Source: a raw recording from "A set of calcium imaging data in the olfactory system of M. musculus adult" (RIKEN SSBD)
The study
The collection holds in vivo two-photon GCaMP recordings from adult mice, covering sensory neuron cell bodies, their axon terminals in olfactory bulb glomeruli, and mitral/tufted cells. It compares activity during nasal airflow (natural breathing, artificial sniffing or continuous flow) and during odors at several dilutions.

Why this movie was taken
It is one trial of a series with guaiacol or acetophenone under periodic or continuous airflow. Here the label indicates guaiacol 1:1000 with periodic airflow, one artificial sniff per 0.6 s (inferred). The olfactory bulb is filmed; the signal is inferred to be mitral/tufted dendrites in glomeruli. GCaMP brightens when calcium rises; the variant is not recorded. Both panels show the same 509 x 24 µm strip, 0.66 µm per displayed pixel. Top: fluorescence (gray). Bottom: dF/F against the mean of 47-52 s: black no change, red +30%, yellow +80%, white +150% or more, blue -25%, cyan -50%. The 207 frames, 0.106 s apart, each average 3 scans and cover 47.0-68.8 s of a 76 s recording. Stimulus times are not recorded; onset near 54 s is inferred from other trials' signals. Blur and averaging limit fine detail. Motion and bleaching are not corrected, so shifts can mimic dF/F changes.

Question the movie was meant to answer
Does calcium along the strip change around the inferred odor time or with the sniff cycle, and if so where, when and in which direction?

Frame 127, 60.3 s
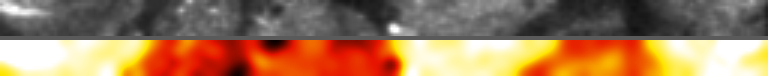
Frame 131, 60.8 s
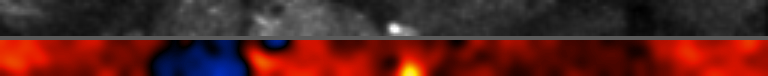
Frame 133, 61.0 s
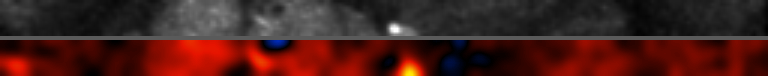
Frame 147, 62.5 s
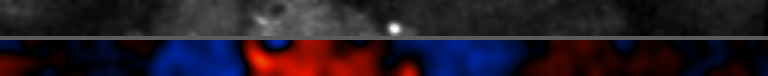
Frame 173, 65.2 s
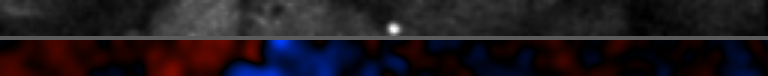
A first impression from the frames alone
An odor-excited glomerulus drains for seconds, reverses its sniff ripple, then loses its airflow response. Seen: before odor the larger neighbour cycles with the 55 µm patch. After the last burst it stays about +20% while the patch dips (61.3, 61.9 s), then sinks to about -20 to -25% by 67.8-68.8 s. It stays low even when the patch peaks at 66.9, 68.2 and 68.8 s. Its level resembles a baseline sniff trough, so the sniff peaks may be missing rather than a new tonic suppression added. Inference: guaiacol may leave a seconds-long loss of airflow drive through receptor adaptation, presynaptic GABA-B or dopamine D2 inhibition of the terminals, or postsynaptic inhibition. The switch from reversed ripple to almost no ripple suggests two successive states. A local focus change could lower the mean, but does not easily abolish the rhythm alone. The earlier summary reports a similar fall in acetophenone trials.

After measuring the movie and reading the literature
Odor briefly silences a glomerulus's response to airflow
In three recordings of one mouse brain region, a smell-processing unit that normally pulses with each puff of air nearly stopped pulsing for the eight seconds filmed after an odor, while at least one neighbouring unit went on pulsing.

What could not be tested comes first: no sensory terminals were filmed, no drug, blank odor or red marker was available, and the movie ends before recovery. Cause is therefore inference; what follows concerns one glomerulus in one field.

Before odor, the larger neighbour brightens with every puff of air, in step with the 55 µm patch. During guaiacol its ripple fades. Afterwards its level drains from about +40% through zero at 65 s to the level of its old sniff troughs, while its ripple is 0.30, 0.19 and 0.18 of normal; the patch keeps 0.90-0.97. The reader's observation holds, except that the loss begins during the odor and a small ripple remains.

The loss repeats in 3 of 3 periodic trials: in the two acetophenone trials 0.02-0.07 of the rhythm remains. The reversed ripple is real but occurs in 1 of 3. There the neighbour was above its local mean at 11 of 11 patch peaks before odor and 2 of 8 afterwards. Its return to phase is weak (2 of 4 peaks). Two successive circuit states are not shown; residual odor or out-of-phase inhibition could each reverse it.

The odor matters. The patch is spared by guaiacol, but in 2 of 2 acetophenone trials it responds strongly, loses rhythm, then recovers to 0.71 and 0.84. This, the stable registration and territories that keep pulsing argue against failed airflow, focus or bleaching. Averaging three scans would keep 95% of the rhythm.

Sensory-neuron adaptation is my first choice, at about even odds. Glomerular habituation to odor has been traced to sensory neurons (PMC4585128), though tested with odor and not clean air. Several measurements go against a simple version. Over 15 territory-trial pairs, odor response did not predict the remaining rhythm (Spearman -0.18 to -0.25, not significant). The left territory, not excited by acetophenone, still fell to 0.57 in one of two trials. The neighbour, with a modest mean response, loses most. Bulbar inhibition therefore stays a serious rival; output adapts beyond input in other work (PMC8474650).

'Missing peaks without suppression' is not general: after acetophenone the level falls below its trough, and in 2 of 2 continuous-airflow trials, with no rhythm to lose, it falls similarly and then recovers. Faster recovery there is confounded with trial order.

What is left as new is narrow: near-loss of the clean-air rhythm in a particular glomerulus after odor. I found no printed report, but the likely source paper could not be opened and may plot it.

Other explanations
1. Bulbar inhibition (presynaptic GABA-B/D2, or periglomerular/granule onto dendrites), about 35%, alone or with adaptation. For: the loss is not ranked by odor response; the left territory, not excited by acetophenone, lost rhythm in 1 of 2 trials; after acetophenone the neighbour is at about -0.34 to -0.37 late, below its sniff trough of -0.18 to -0.20. Against: level below trough can also mean loss of drive, because calcium does not fully decay within 0.6 s (inference). Untested by drugs.
2. Residual odor or slow odor-evoked activity behind the high tail and reversed ripple, about 50% for that phase only. For: reversal is confined to the decaying level; incomplete clearance is recognised in print. Against: other guaiacol-excited glomeruli decay faster and do not reverse.
3. Out-of-phase inhibition on a weakened drive for the reversal: not excluded.
4. Focus, motion or bleaching as cause of the loss of rhythm: under 5%. They may contribute a little to the mean.
5. Cumulative adaptation across trials: baseline rhythm is normal before each periodic trial. Recovery in continuous airflow (-0.01 to -0.04 at the end) versus periodic (-0.34 to -0.37) is confounded with trial order.

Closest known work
NEAREST OPENED: PMC4585128 (passages). 30 s of odor lowers later mouse glomerular odor responses to about 70% at 1 min, recovering by 6 min; ascribed to sensory neurons. Same: odor history weakens glomerular drive. New here: the weakened signal is the clean-air rhythm, in one glomerulus, with near-total loss.
PMC8474650 (passages): output adapts more than input to repeated odor; some output glomeruli turn from excitation to suppression. Differs: not the airflow rhythm.
PMC6597857 (passages): artificial inhalation with GCaMP; transients after odor ascribed to incomplete clearance; clean-air responses and clean-air suppression. Differs: no post-odor loss of rhythm in the passages read.
PMC7378796 (passages): sniff locking of inputs and projection neurons; no post-odor loss in passages read.
PMC3027679 (passages): nasal airflow drives mitral/tufted rhythm in rats; no post-odor loss in passages read.
PMC4672005, PMC3610170, PMC6397952 (passages): adaptation or habituation of odor responses.
PMC4299258: not openable.

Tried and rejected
Focus, motion and bleaching as cause of the lost rhythm: rejected, with the local-texture caveat above. Failed airflow: rejected, since the patch (guaiacol) or left territory (acetophenone) keeps pulsing. Optical spill from neighbours as the reversed ripple: rejected, since spill from in-phase tissue would be in phase.
Averaging and projection: the 3-scan averaging passes 95% of a 1.67 Hz signal by calculation, is the same before and after odor, and cannot reverse one glomerulus only. Display clipping affects the compact body, not the neighbour at these levels. The excerpt stops at 68.8 of 76 s, so duration is a lower limit.
'Only sniff peaks are missing': fits the end of this movie, fails for acetophenone and continuous airflow.
'Loss scales with odor response': tested, not supported.
Control for the measure: 15 of 15 territory-trials show a periodic baseline rhythm (0.23-0.31); the 10 continuous-airflow ones give 0.002-0.084.

